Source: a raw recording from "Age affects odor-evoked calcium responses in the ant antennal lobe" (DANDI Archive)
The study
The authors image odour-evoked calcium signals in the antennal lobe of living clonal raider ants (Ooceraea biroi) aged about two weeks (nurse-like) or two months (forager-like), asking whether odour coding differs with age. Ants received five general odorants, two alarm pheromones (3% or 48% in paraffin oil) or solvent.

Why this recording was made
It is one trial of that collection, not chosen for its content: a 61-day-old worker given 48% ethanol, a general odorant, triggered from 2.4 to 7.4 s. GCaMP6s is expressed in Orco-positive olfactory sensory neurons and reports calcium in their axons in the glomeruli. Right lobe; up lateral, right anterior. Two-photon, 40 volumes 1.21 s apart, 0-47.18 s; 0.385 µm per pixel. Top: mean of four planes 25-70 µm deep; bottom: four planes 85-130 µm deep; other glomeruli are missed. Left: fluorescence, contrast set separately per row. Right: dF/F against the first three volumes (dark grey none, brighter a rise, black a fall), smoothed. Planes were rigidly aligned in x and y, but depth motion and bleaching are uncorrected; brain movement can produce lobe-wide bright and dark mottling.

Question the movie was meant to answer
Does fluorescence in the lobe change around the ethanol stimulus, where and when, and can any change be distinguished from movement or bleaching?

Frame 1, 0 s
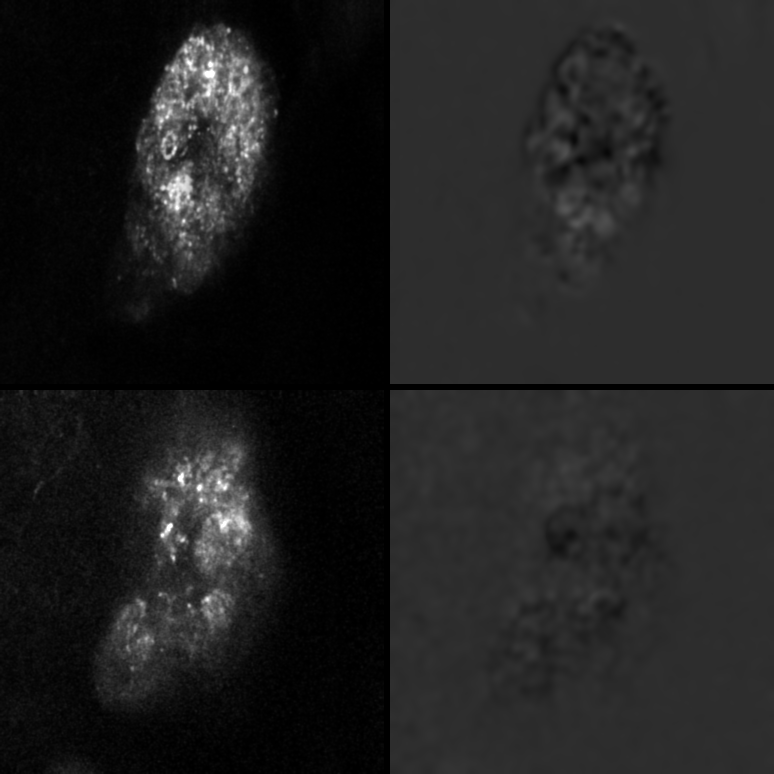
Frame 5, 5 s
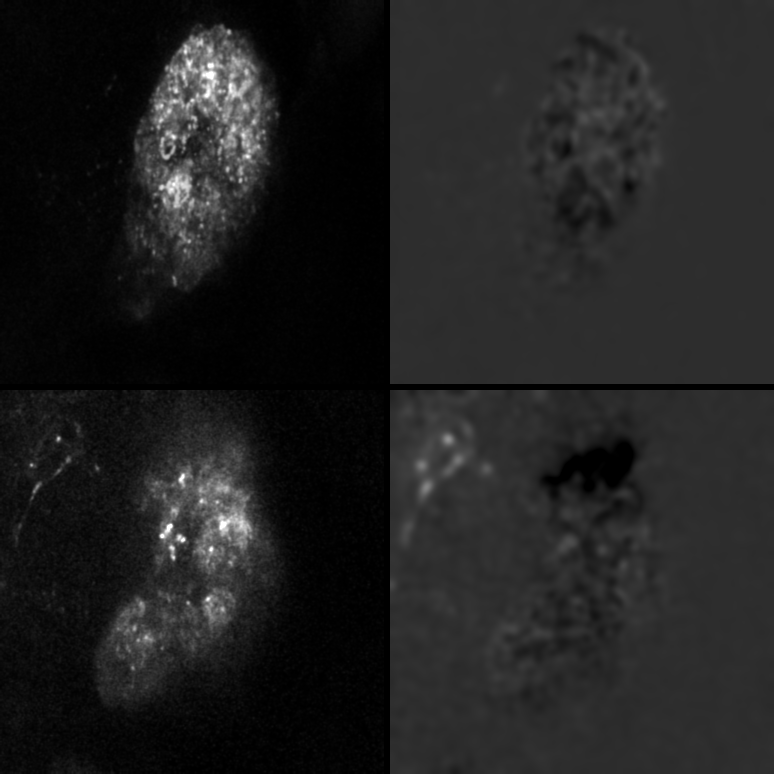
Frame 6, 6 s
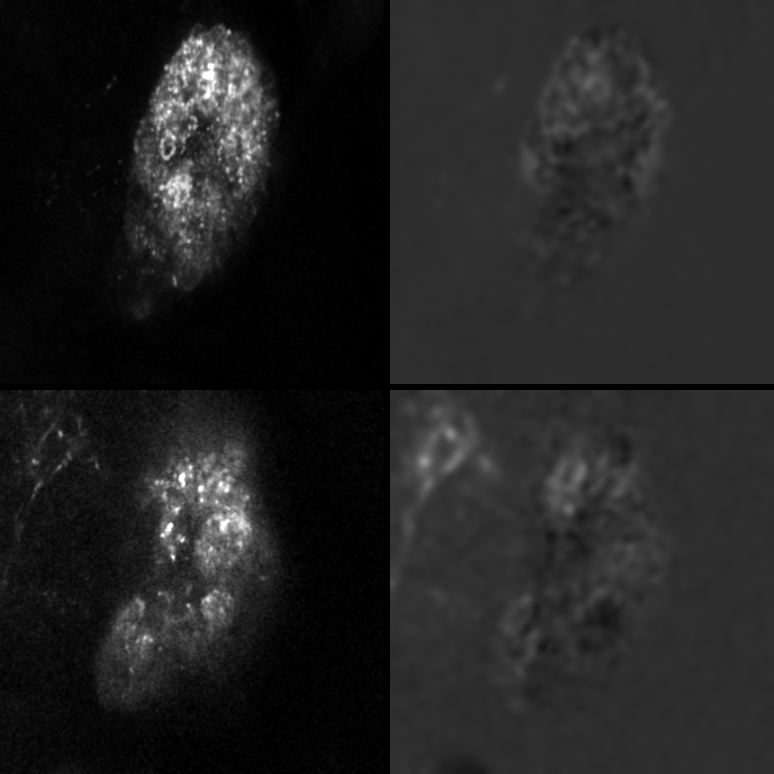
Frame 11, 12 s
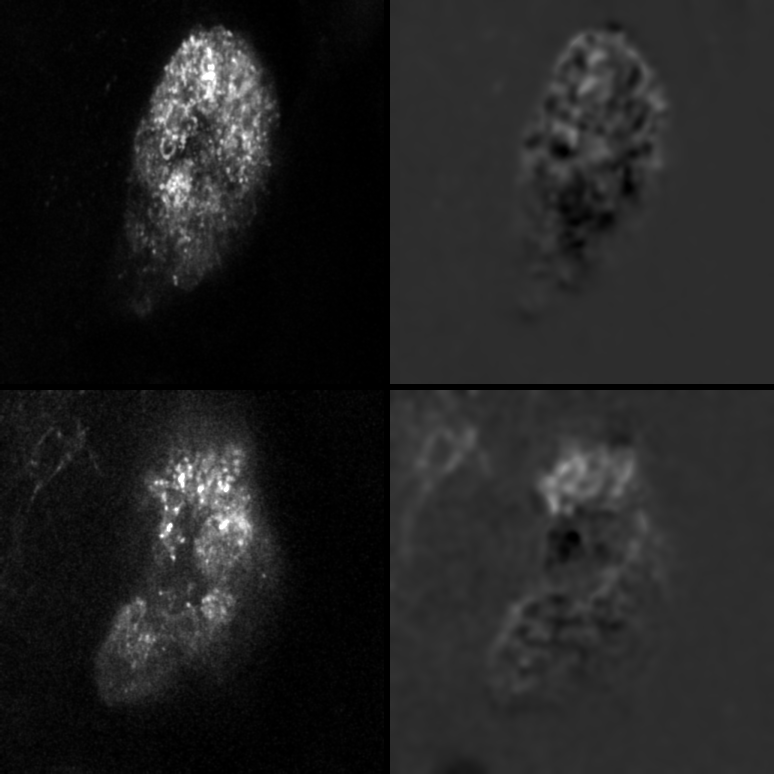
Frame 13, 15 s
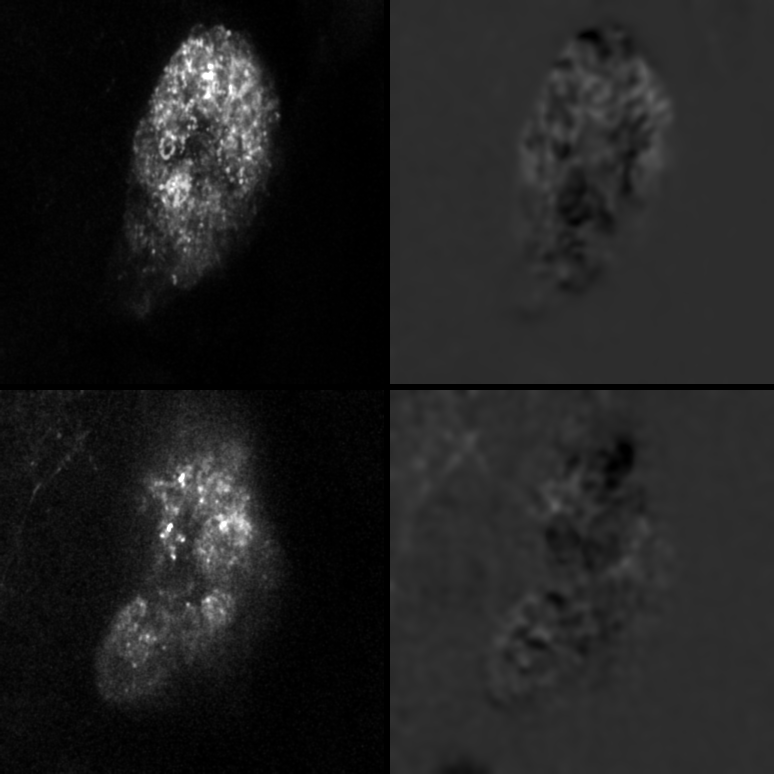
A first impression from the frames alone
Neurites outside the glomeruli give the clearest ethanol-timed calcium signal. Seen: nothing clear at 4 s. At 5 s a crossing, beaded network appears in one volume, stays bright to about 10 s and fades smoothly by about 16 s, with its outline kept throughout. It never returns during later shifts or the 42 and 47 s lurches. The notes report a fourfold rise and the same beads in a second ethanol trial. Known: GCaMP6s here is meant to report Orco-positive axons inside glomeruli, so thin varicose processes outside the lobe are not explained by the background. Inference: they could be stray sensory axons, or central or modulatory neurites with off-target expression that are driven by the odour, airflow or arousal.

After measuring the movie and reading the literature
Threads outside ant smell centre brighten around ethanol
In both ethanol trials filmed in one ant, fine beaded threads lying outside the main smell centre brightened about fourfold within about three seconds of the odour trigger and then faded, but no odour-free trial was available, so it is not known whether the odour itself, the air puff or something else caused it.

The antennal lobe is where ant smell axons end, and in this line the calcium reporter is meant to sit in those axons. No solvent or air-only movie, single-plane data or staining was available, so what drives the signal described here, and which cells carry it, are untested.

What is seen: in 2 of 2 ethanol trials of one ant, beaded threads outside the lobe brighten and fade. They are faintly visible before the response, jump at 4.84 s, hold for several seconds and decay with a time constant of 4-5 s. With a mask drawn in the other trial the rise is 3.6- and 4.4-fold. Five segments rise together.

Focus is the main artefact, because each image averages four planes and depth motion is uncorrected. I compared frames with equally matched lobe images but outside the response: 25 in one trial and 7 in the other. Threads there were at 1-14 and 3-22 units, against 57 and 64 in the response. So I infer calcium in these two trials. Against that, thread brightness does correlate with focus over the whole recording, so the late fall below baseline is partly unexplained.

The threads lead top-plane lobe regions in both trials: 0.58 against 0.16 of plateau, and 0.98 against about zero. The order of scanning planes could account for up to about 0.44 s; with that allowance the lobe reaches 0.24 and 0.08. In two other movies the intervals overlap, so I claim the lead for this ant's ethanol trials only.

The finding is not shown in other animals. A similar-looking arc in a second ant brightens weakly but fails the focus-matched test; a third ant given ethanol and a fourth given 3-hexanone show no clear thread rise. In the same ant, alarm pheromone left the threads almost out of focus, so ethanol selectivity is untested.

The first reader's observation therefore holds, with the correction that threads brighten in place rather than appear. The interpretation as stray sensory or central neurites is plausible but open. The nearest paper I opened, PMC5063964, shows Orco-labelled mosquito axons outside the lobe; a stimulus-timed response in such processes, in an ant, is what remains new. Airflow alone can activate olfactory centres in bees and flies. The source text reports only the lobe and glomeruli; its figures and earlier methods paper were not readable here.

The decisive test is this ROI in single planes across all 21 odour trials and any solvent trials of this ant, and then of others, followed by tracing.

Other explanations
1. Orco-positive sensory axons with a target outside the lobe (e.g. from the mouthparts), about 40%. For: Orco-driven driver; precedent in mosquitoes (PMC5063964). Against: early onset and branching, both weak evidence at 1.21 s sampling.
2. The trigger is not ethanol but valve, airflow, vibration or arousal; this concerns cause, not identity, about 45%. For: early onset; signal already high and falling before odour; in the alarm-pheromone trial a separate bead row rises and falls with a similar course (127, 34, 115, 150, 170 at frames 1-5; 23 at frame 13), though focus is unstable. Against: constant nominal airflow; no clear rise in two other ants.
3. Focus or tissue movement, about 8% for the two trials. For: lobe correlation falls at frame 5; correlations in a check. Against: focus-matched frames.
4. Autofluorescent trachea, under 3%: would not rise fourfold in place.
5. Display scaling, saturation or repeated frames: excluded (fixed contrast).

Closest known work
Nearest opened: PMC5063964 (passages). Orco-QF2 mosquitoes have Orco+ axons outside the lobe, in the suboesophageal zone. Same: Orco driver labels processes outside the lobe. New here: an ant, and a stimulus-timed fluorescence response in such processes, in one animal.
PMC11265976 (opened, passages): same dataset; lobe and glomeruli only.
PMC8691435 (opened, passages): clean air activates honeybee glomeruli. Same: odourless part of a stimulus can drive signals. Differs: glomeruli, species.
PMC2603598 (opened, abstract passages): fly mushroom body responds to airflow. Differs: neuron type, species.
PMC5030083, PMC6660217 (search abstracts only): serotonergic neuron inhibited by odours in the fly lobe. Differs: sign, identity known.
PMC13733831 (opened, 2,027 characters, no match).

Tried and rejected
All results against the reading:
- Cross-ant repeat: rec_16040962 fails the focus-matched test (37.9 against 49.6; Spearman 0.77 outside the response; it rises already at frame 4 and again at frames 16-18). My earlier 'probable second ant' is withdrawn. Template registration across ants was inconclusive, 0.20-0.30.
- Lead: clear in 2 of 2 trials of this ant only. In rec_16040962 thread 0.67 [0.49-0.92] and top lobe 0.46 [0.37-0.77] overlap; in rec_16045879 0.76 [0.43-1.67] and 0.45 [0.25-0.65] overlap. Deep lobe blocks in main are motion-contaminated (negative at frame 5).
- Volume timing: top and deep planes are sampled up to about 0.44 s apart (12 planes at 27.5 per s; inference; scan direction not stated). Shifting the lobe by 0.44 s gives 0.24 and 0.08 against thread 0.58 and 0.98, so the lead shrinks but stays.
- Odour selectivity: the flat alarm-pheromone trace became a small transient after tracking; negative discarded.
- Late loss below baseline: drift, bleaching or calcium fall not separated.
- Averaging: each deep image is the mean of four planes 15 µm apart, with per-plane xy alignment and resizing. This dilutes the signal, mixes depths, and could pass a depth shift off as brightening; the 3-volume baseline and dF/F display were not used for the numbers.

